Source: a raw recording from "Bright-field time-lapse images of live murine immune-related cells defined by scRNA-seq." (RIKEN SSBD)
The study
Single live mouse cells were filmed in bright field, then isolated by an automated cell picker and profiled by single-cell RNA sequencing, which gave each cell its type. One set covers three cell lines (T cell, leukemia, hematopoietic progenitor); the other covers primary peripheral blood mononuclear cells (CD4+ T, CD8+ T and B cells).

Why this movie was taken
It is one of many single-cell recordings in the blood cell set, made to pair a cell's live appearance with its sequenced type. This cell was typed as a primary CD4+ T cell. Greyscale transmitted light, Nikon Ti2-E, 20x objective, one focal plane; there is no fluorescent marker, and brightness is optical contrast that depends on focus. 30 frames, 1 min apart, 0 to 29 min. The field is a 32 x 32 µm crop, enlarged 4x to 0.08 µm per pixel, so the enlargement adds no real detail. Contrast is fixed; no frames were dropped or averaged. The crop appears to be re-centred on the cell in each frame (inferred), so travel across the dish cannot be read. No treatment or stimulus is recorded; medium, temperature and substrate are unknown.

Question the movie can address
What do the outline, size, internal texture and surroundings of one live CD4+ T cell look like over 29 min, and do they change?

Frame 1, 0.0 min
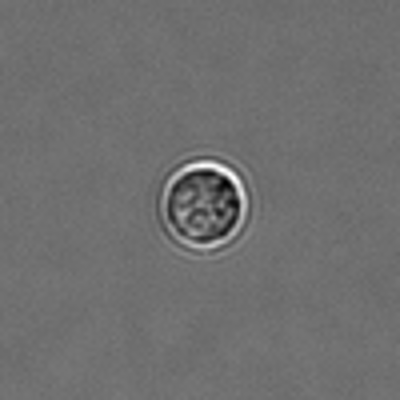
This CD4+ T cell is at rest: a small, round, solitary helper lymphocyte with no front or rear. Its body spans roughly 6 to 7 µm, allowing for the diffraction halo, which fits a quiescent mouse T cell rather than an activated blast, since blasts usually grow well beyond this. In such cells the nucleus fills most of the volume, leaving a thin shell of cytoplasm with a few mitochondria. The mottled interior therefore probably reflects mostly clumped chromatin, with some overlying organelles, though one unlabelled focal plane cannot separate them.

The smooth circular edge suggests that cortical actomyosin tension and membrane are evenly balanced around the cell; no bleb, lamellipodium or trailing uropod is visible. T cells elsewhere polarise and crawl when given chemokine and adhesion ligands, or flatten against an antigen-presenting cell. Here no neighbour lies within the field and no stimulus is recorded, so a rounded, probably weakly adherent state is expected. Microvilli would be too fine to resolve.

The intact rim and textured interior give no sign of lysis, but one frame cannot prove viability. The next 29 minutes test whether the cell holds this shape, volume and internal arrangement, or polarises, blebs, swells or shrinks.

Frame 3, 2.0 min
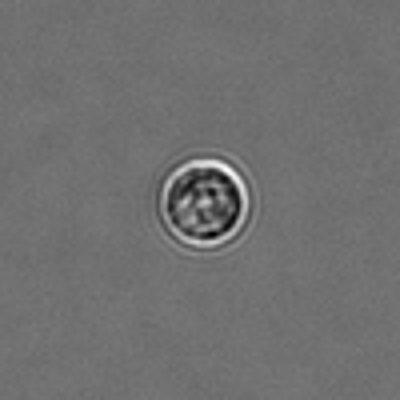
The T cell is being carried along while it keeps its volume and round shape. Measured against faint fixed texture in the background, it travels about 10 µm in the first minute and 4 µm in the second. The outline keeps the same diameter with no sustained bulge, so the cell is not crawling in the usual sense of a lymphocyte with a front and rear. Inside, the mottling seen at the start is largely replaced within the first minute. The next minute probably changes it less: a dark arc beneath the membrane on one side persists while the central granules shift.

This pace bears on what the mottling is. In other cells, marked chromatin domains wander over less than a micrometre (PMC3961414), so heterochromatin clumps should not reshuffle this fast. Probably the whole cell, weakly attached, rolled as it was displaced, since travel of one cell diameter without slipping would turn it by more than 100°. Mitochondria and vesicles moving in the thin cytoplasm, or a small focus shift, could add to it. Drift of the stage could contribute to the apparent travel, and none of this demonstrates active motility.

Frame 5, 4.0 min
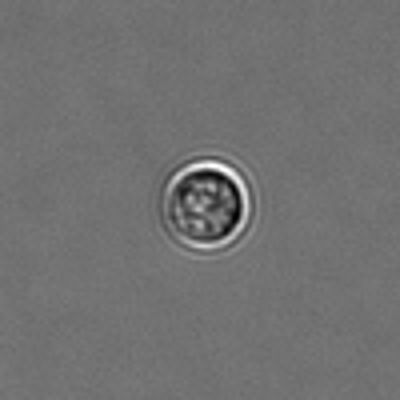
The T cell stays rounded and quiescent in shape while it keeps travelling, by about 7 µm and then 11 µm in these two minutes. Its diameter and smooth edge hold through 4 min, so cortical tension and volume still look steady, with no protrusion or front-rear axis. The central granules are rearranged again in each minute, so the change after the start was not a single settling jolt. Rolling of a loosely held cell carried by flow in the medium is the simplest guess; nuclear turning or organelle traffic could contribute.

The dark arc beneath the membrane becomes broader and more continuous by 3 min, with its densest part roughly 80° further round the rim than at 2 min, and it stays on that side at 4 min. The bright halo outside the membrane does not swing with it. The arc may therefore combine cell contents that turn with the cell and an optical bias fixed to one side, and it is not evidence of polarity. An off-centre nucleus is possible but unproven.

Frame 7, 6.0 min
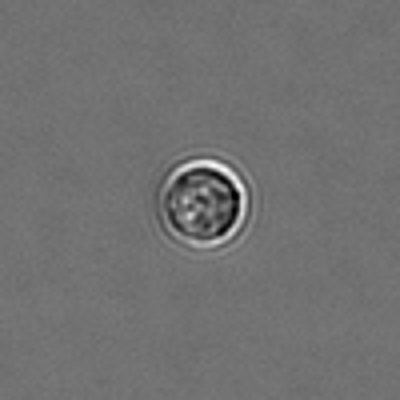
The T cell remains rounded at nearly constant size as it is carried a further 5 µm and then 9 µm, and its interior still turns over from one minute to the next. The granules at 4 min give way to elongated, curved streaks at 5 min and to separate granules again at 6 min, with no feature I can follow through all three views. That fits repeated changes of orientation as a loosely held cell rolls better than transport inside the cell, though moving mitochondria or small focus shifts could contribute.

The dark layer beneath the membrane now runs more completely around the cell, including the side opposite the arc, where it was faint. The arc stays strongest on the side of the brightest halo, supporting a partly optical origin, but by 6 min it is uneven, with a dense spot beside a slight corner in the outline. An organelle pressed against the cortex, or a small local cortical deformation, could produce this. The corner is near the resolution limit and clear only at 6 min, so it is not yet a protrusion or a sign of polarisation.

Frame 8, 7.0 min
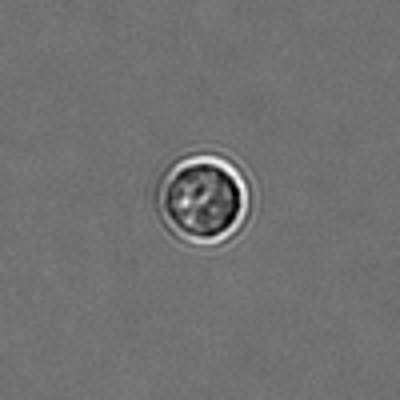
The T cell's cortex is smooth and round again: the slight corner seen at 6 min has gone within a minute, and the dense spot beside it has merged into an even dark layer. That rules out a growing protrusion. A brief cortical ripple, an organelle passing under the membrane, or small changes in focus or view near the resolution limit could each explain it. Diameter is unchanged, so volume still looks steady, and the cell is carried about another 5 µm.

A pair of bright granules on the side opposite the dark arc, and a dark body near the centre, have possible counterparts about half a micrometre away. The interior as a whole, however, resembles the view a minute ago no more than it resembles views many minutes apart, so these pairings may be chance and the turnover is not clearly slower. The arc broadly holds the side where the halo is brightest, again pointing to a partly optical origin.

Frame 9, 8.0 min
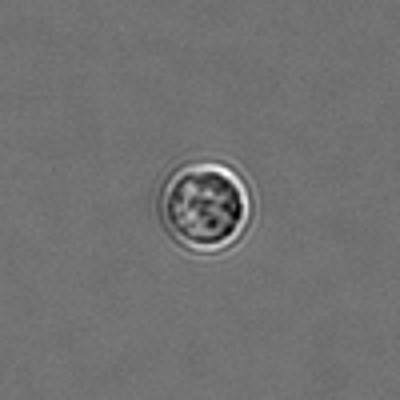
The T cell keeps its volume and overall roundness while its interior is replaced again, and it is carried about 4 µm. The bright granule pair and dark central body that I tentatively matched at 7 min can't be followed further. A compact dark body now lies off-centre toward the arc side, among shorter, branching patches. Renewed rolling of a loosely held cell remains the likeliest cause, with organelle movement or a small focus change also possible.

The dark layer beneath the membrane, even at 7 min, is now thinner on most sides, and the arc has broken into dense patches on its original side. A fixed lighting effect may favour that side but wouldn't alone make it patchy, so organelles or chromatin near the cortex probably contribute.

A shallow dent interrupts the rim beside the bright interior patch. Like the earlier corner, it could be a brief cortical ripple or an effect of focus, and a single frame does not show polarisation.

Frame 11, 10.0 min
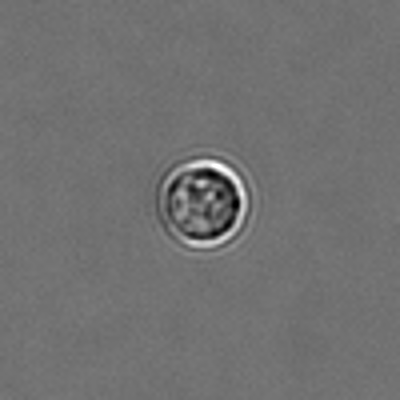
The T cell is coming to rest on its support: it moves about 2 µm by 9 min and only about 0.5 µm in the next minute, after steps of 4 to 11 µm in every earlier minute. A free body of this size would wander more than that by heat alone, so it has probably touched or loosely stuck to the dish, although a change in flow or stage drift could also halt it. Its smooth rim is restored as well. The shallow dent at 8 min has gone by 9 min, making it as brief as the earlier corner; neither grew into a protrusion, and diameter is steady.

As the cell slows, its contents become easier to follow. The interior at 9 min resembles that at 8 min more than in any earlier minute. One compact dark body, off-centre at 8 min, has possible counterparts at 9 and 10 min that shift along the arc side by about 1 µm each minute. The rest of the mottling doesn't follow closely by 10 min, so a slow roll combined with separate organelle movement would fit; directed transport cannot be claimed.

The patches beneath the membrane merge into a broad dark layer by 9 min, with a dense spot within it at 10 min. Such rapid reversal argues against stable organelle build-up there.

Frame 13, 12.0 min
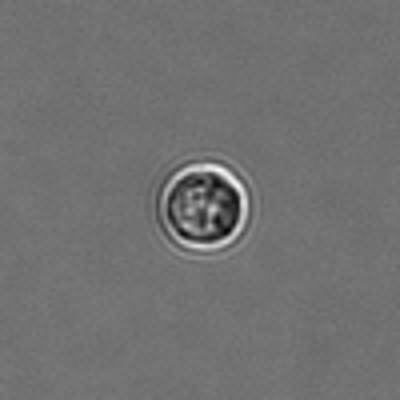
The T cell stays almost in place, moving 0.3 µm and then 1.2 µm, while its cortex deforms slightly and the cell as a whole stays small and round. At 11 min the rim rises to a blunt corner with a straighter stretch beside it, and by 12 min the corner is gone and that stretch is flattened, with a shallow dent. This may be one deformation developing over two frames, unlike the earlier single-frame irregularities. Locally uneven actomyosin tension, or a fold of membrane turning into view, could cause it. Diameter is steady and nothing extends outward, so it is not polarisation.

With the cell nearly still, the interior at 11 min keeps the closest resemblance yet to the minute before, shifted by about half a micrometre: a bright granule beneath the corner and a fainter dark body behind the flattened stretch lie close to counterparts at 10 min. That supports rolling with travel as a cause of the faster turnover seen earlier. By 12 min neither can be followed, although the cell has hardly moved, so turning in place, organelle movement or a small focus change must also be able to renew the view.

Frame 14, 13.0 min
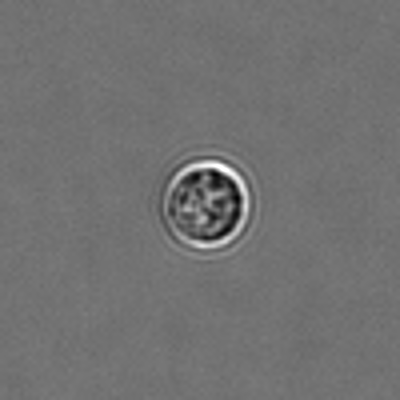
The T cell's cortex is rounding up again at unchanged diameter, so the flattening that developed over 11 and 12 min is relaxing rather than growing into a protrusion. The cell still holds its place, moving about 1 µm. The flat stretch has mostly filled out, leaving a slight irregularity about 1 to 1.5 µm further along the rim. It could be the remnant of the same fold, carried round by a small rotation, or a new ripple in the cortex; one-minute sampling can't tell these apart. Either way, volume is held and no front or rear forms.

The interior turns over again without travel. Two dark patches now sit beneath the membrane near the irregularity, with a bright gap between them, while several compact dark bodies occupy the centre without clear counterparts at 12 min. A bright granule on the side away from the dark layer may persist, but its neighbours don't keep their spacing. Turning in place plus separate organelle movement probably explains this. The dark layer has thinned on one side and stays dense opposite, consistent with a partly optical asymmetry.

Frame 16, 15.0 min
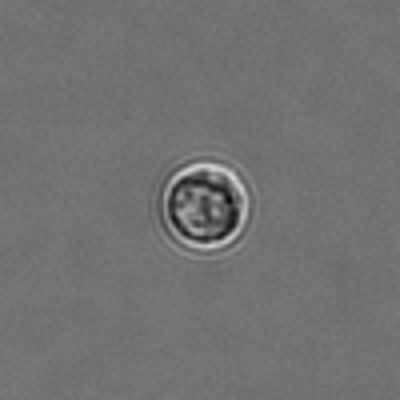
The T cell is on the move again and shows an inner boundary separate from its surface, the clearest structural change so far. It travels about 2 µm by 14 min and nearly 8 µm in the next minute, ending its rest. At 14 min the contents have turned over again inside a round outline, with dark material reaching inward from the cortex. By 15 min a continuous dark border has pulled away from the rim along one side, leaving a paler crescent up to about 1 µm thick with a bright spot in it; elsewhere the border still follows the rim.

The cell may have rolled so that an off-centre nucleus and its cap of cytoplasm are seen from the side, the bright spot perhaps being an organelle. Travel of 8 µm would turn a freely rolling cell of this size by well over 100°. A low, broad bleb, where membrane lifts from the cortex, is the main alternative. The rim above the crescent is slightly angular but does not measurably bulge, and overall diameter is almost unchanged, which favours the off-centre view. The paler halo allows for a small focus change.

Because the border moves inward along part of the arc's side, the dark layer cannot be only a fixed lighting effect.

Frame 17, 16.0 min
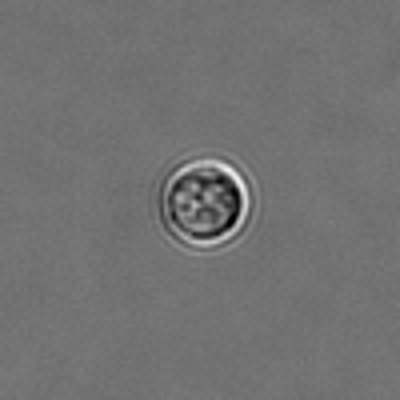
The T cell has largely lost the inner boundary seen at 15 min, so the separation between contents and surface was short-lived. The paler crescent has shrunk to a lens roughly 2 µm long beneath the rim, backed by dark patches, and along the rest of that side the dark layer lies against the surface again. The rim is smooth and round at unchanged diameter, and its slight angularity has gone.

This doesn't settle the cause. Blebs in other cells retract over one to two minutes as a re-formed cortex contracts beneath the membrane (PMC4632591), so the pace fits. A roll that turned an off-centre nucleus and its cytoplasmic cap away from side view would fit as well. The cell was carried another 8 µm in this minute, enough to roll it well round, and the interior has changed right across the cell, with rounded bright granules now separated by compact dark bodies. A local bleb alone wouldn't explain that, so rolling is favoured. Neither reading implies polarisation.

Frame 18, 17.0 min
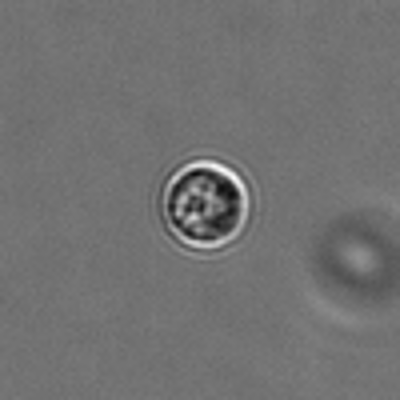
The T cell now shares its surroundings with a blurred, round body, but it stays rounded and shows no clear response. The newcomer was absent a minute ago. The T cell itself has travelled about 11 µm toward that side, which alone is just enough to bring a still body into view. The body lies well outside the T cell's focal plane, so its apparent size of 7 to 10 µm is unreliable; it is probably another cell or a particle suspended in the medium. Roughly 5 µm separates the two in projection, so there is no sign of contact, and nothing extends from the T cell toward it.

The T cell's diameter is unchanged. The last of the crescent beneath the rim has gone, and the rim is slightly flattened nearby, beside two dense patches. The formerly continuous dark arc is now broken and diffuse, while the interior has been replaced again. Rolling with this travel, perhaps with local cortical deformation, fits best, and similar turnover preceded the newcomer.

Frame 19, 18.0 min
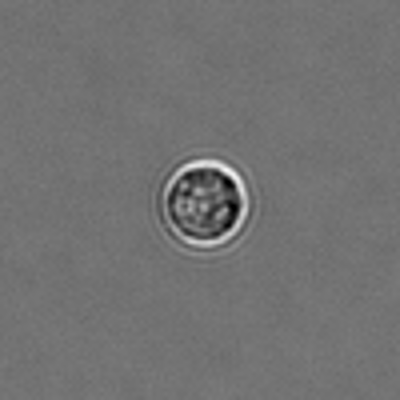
The T cell is alone again and still rounded, so the brief visitor left no visible contact, attachment or polarising response. The T cell has moved about 7 µm toward the side where the visitor lay, so a still body would now sit close beside it and in full view. The visitor must therefore have moved off by itself, either sideways by roughly 12 µm or more or far out of the visible depth. That exceeds the usual thermal wandering of a cell-sized body in a minute, so flow through the medium, or settling, is likely.

The slight flattening has mostly rounded out at unchanged diameter, making it another transient cortical irregularity. The interior turns over to finer, fainter mottling, while the dark layer strengthens on its usual side and partly encloses an elongated bright patch, perhaps an organelle or a paler gap in the chromatin. Rolling probably still renews the view. Travel of 7 µm without slipping would turn the cell by more than 100°, and heat alone would turn a free sphere this size by about 40° around any axis each minute, though contact with the dish would slow that. The turnover does not require active motility.

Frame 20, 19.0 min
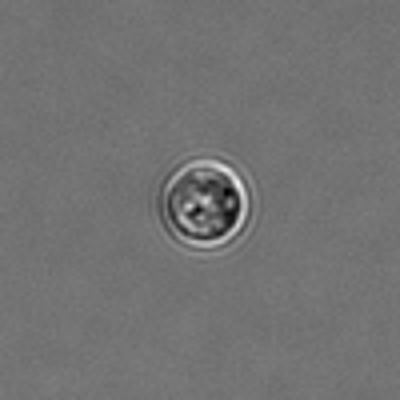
The T cell stays rounded at nearly constant diameter, with another shallow cortical change and an almost wholly new interior view after about 6 µm of travel. A short stretch of rim on the side away from the dark arc is now straighter, the dark layer beneath it has faded to an even grey, and a small pale lens lies beneath the neighbouring rim. A local drop in cortical curvature, or a smooth patch of cytoplasm turning into view, could produce this. The halo dims around most of the cell, so a small focus change probably contributes. Nothing extends outward, so there is still no sign of polarisation.

Inside, the fine mottling gives way to bright granules with a compact dark body between them. The elongated bright patch in the arc may have a counterpart in a smaller bright spot about 1 µm away, now nearer the cortex and flanked by dark patches. A modest roll could carry a structure that far and foreshorten it, but the match is uncertain, and organelle movement remains possible. The surroundings stay empty, so the turnover again needs no visible neighbour.

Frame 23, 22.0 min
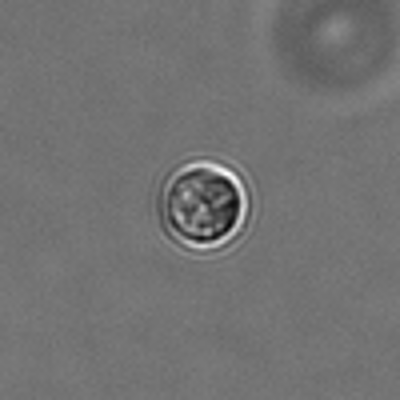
The T cell shows a second brief separation between its contents and surface, and still does not polarise. At 20 min a dark border again sits inside the rim along the arc side, leaving a pale crescent. By 21 min the border has broken up, with dark material curving around bright granules and paler material beneath the neighbouring rim. By 22 min the dark layer is back against the surface, which is slightly flattened where the crescent had been. The cell travels about 5, 2 and 6 µm over these minutes.

Flattening also followed the crescent seen at 15 min, as it might if a low bleb retracted while cortical actomyosin reassembled. But the outer rim lifts by no more than about 0.2 µm while the border shifts inward by nearly 1 µm, the whole interior changes too, and diameter stays nearly constant. An off-centre nucleus and cytoplasmic cap rolling through side view therefore fits better. The halo is at its palest at 21 min, so a focus change probably exaggerates the effect.

A blurred body returns at 22 min, about 9 µm away in projection and out of focus; whether it is the earlier visitor is unknown. The flattening faces it, but the crescent there came first, so this is no evidence of a response.

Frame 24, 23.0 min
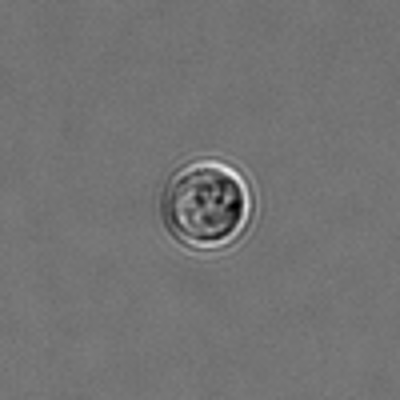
The T cell is alone again and remains rounded, with no attachment or polarising response to its second visitor. The T cell was carried about 6 µm, largely away from the visitor, and this accounts for most of the separation. A still body would have left only its edge in view, so the visitor probably moved a little as well, or out of the visible depth.

The flattening that followed the crescent persists weakly, so that stretch of cortex is relaxing slowly or still turning through view. On the opposite side, the bright rim has dimmed to grey outside a dark border that sits slightly further in. A thin cap of cytoplasm, a very low bleb or a small tilt or focus change could cause this; overall size is nearly unchanged, and nothing clearly protrudes.

Two compact dark bodies now lie near the centre without secure counterparts a minute ago. A dense patch in the arc does keep its place and darkens. It lies on the side where the halo is brightest, so optics may reinforce it while rolling and organelle movement renew the rest.

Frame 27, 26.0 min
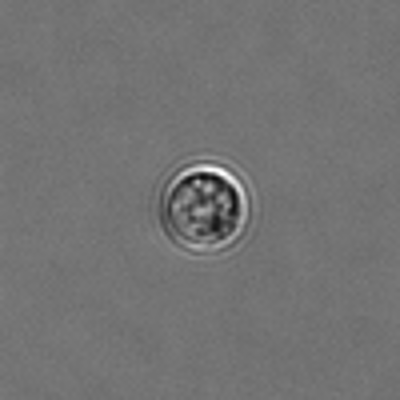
The T cell closes the thin cap seen at 23 min and stays round, small and alone, so that separation never developed into a protrusion. It is carried about 5, 8 and 10 µm in these three minutes. By 24 min the dark border lies back near the surface there. The neighbouring rim is slightly straight and ragged at 25 min, then smooth at 26 min, at nearly unchanged diameter. A cytoplasmic cap turning out of view as the cell rolls would fit, as would a very low bleb retracting under cortical tension.

The dense patch in the arc keeps its place through 24 min, even as a bright central spot appears and the surrounding interior changes. A structure inside a rolling cell should not stay put, so the patch may be partly optical, on the side of the brightest halo. By 25 min it can't be distinguished within a continuous dark layer, the spot has gone, and finer mottling fills the cell.

By 26 min the layer breaks along part of the arc's side, where an elongated dark body lies about 1 µm inside the rim with greyer material outside it, and the halo dims along that stretch. This may be a weaker version of the earlier separations, or a change of focus. No visitor is present, so these changes need no visible neighbour.

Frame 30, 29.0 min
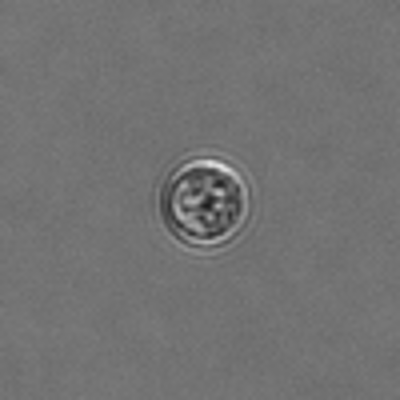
The T cell ends the recording as it began in form: small, round, alone and unpolarised. It is still being carried, by about 8, 8 and 5 µm. The separation suspected at 26 min goes no further. By 27 min the elongated dark body has no clear counterpart and a continuous dark layer lies against most of the surface, while the rim opposite nearly vanishes at 27 min, partly recovers at 28 min and dims again at 29 min. The interior passes from curved streaks and bright granules to fine mottling, then to coarse granules around a central dark body.

At 29 min the dark arc fades to uneven grey and the halo is at its weakest, less than half its early contrast, so focus has probably shifted. The halo still stays brightest on its usual side. Its asymmetry is therefore probably optical, while the arc also depends on cell contents and focus.

Across 29 min the cell moves about 150 µm along a nearly straight path, resting only around 9 to 13 min. A round cell without front or rear is unlikely to crawl so straight, so flow, or stage drift, probably carries it. Its apparent diameter falls by only about 2%, no more than the focus shift could produce, so growth, swelling or apoptotic shrinkage are not supported. Rolling with this travel, plus some organelle movement and slight cortical deformation, is the best guess. An intact outline fits a living, resting cell, but passive rolling would not prove viability.

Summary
This CD4+ T cell behaves as a quiescent lymphocyte that is carried along rather than crawling. Cortical tension keeps it round, probably around a nucleus that fills most of its volume, and it never forms a front or rear. Its body stays about 6.5 µm wide from 0 to 29 min; an apparent 2% narrowing comes with a fading halo and is probably focus. Against faint fixed background texture, the cell travels about 150 µm in a nearly straight path, usually 4 to 10 µm a minute, but rests from about 9 to 13 min. Within its outline, the granular contents change view in nearly every minute. Continuity is clearest while the cell slows or rests, from 8 to 9 and 10 to 11 min. Rolling of a loosely held cell as it is displaced is the likeliest cause, with thermal turning, some organelle movement and small focus changes.

The cortex is not perfectly still. Corners, dents and flattened stretches appear at 6, 8, 11 to 12 and 19 min and relax. At 15 and 20 min a dark border separates from the rim, leaving a pale crescent, and returns within about two minutes; weaker versions occur at 23 and 26 min. An out-of-focus body appears at 17 and 22 min without contact or visible response.

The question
The movie answers this partly. Outline and size are clear: the cell is round and nearly constant in diameter throughout, with only brief, shallow irregularities and no lasting protrusion. Texture clearly changes, but one unlabelled focal plane sampled each minute cannot separate rolling from organelle movement or focus drift. The surroundings are empty except at 17 and 22 min, within a field only 32 µm wide. The crop follows the cell, so its travel shows only against the background texture, and stage drift cannot be excluded. This cell does not stand for all CD4+ T cells: others filmed in the same set elongate or bulge within minutes. Viability is plausible but not proven.

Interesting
1. The cell moves far without polarising (high confidence in relative motion, moderate that it is passive). Three other CD4+ T cells and a B cell from the set drift in the same general direction by about 80 to 235 µm, as flow or stage drift would cause. The rest at 9 to 13 min, with steps of about 1 µm or less, suggests brief contact with the dish. Beads beside the cell and marks on the dish would separate flow, stage drift and crawling.

2. The interior turns over faster than chromatin usually moves, and tends to be better preserved in minutes with little travel, suggesting rolling (moderate confidence). It also changes at 12 and 13 min with almost no travel, so rolling is not the whole answer. If texture partly reports orientation, that is a concern when pairing appearance with cell type. Nuclear and mitochondrial labels could test whether the contents turn together; firmly anchored cells would be useful controls.

3. The contents separate from the rim at 15 and 20 min, each time followed by local flattening. The outer rim barely lifts, so an off-centre nucleus and its cytoplasmic cap rolling through side view is favoured over a low bleb. I am confident of the separation but not of its cause. Membrane, F-actin and DNA dyes, filmed every few seconds in 3D, would distinguish them.

4. The bright halo stays strongest on one side in all 30 frames while the contents turn over, so its asymmetry is probably optical. The dark arc beneath it shifts round the rim at 3 min, becomes patchy at 8 min and moves inward at 15 min, so cell contents contribute to it too (moderate confidence). Imaging beads, then rotating the dish, would separate them.

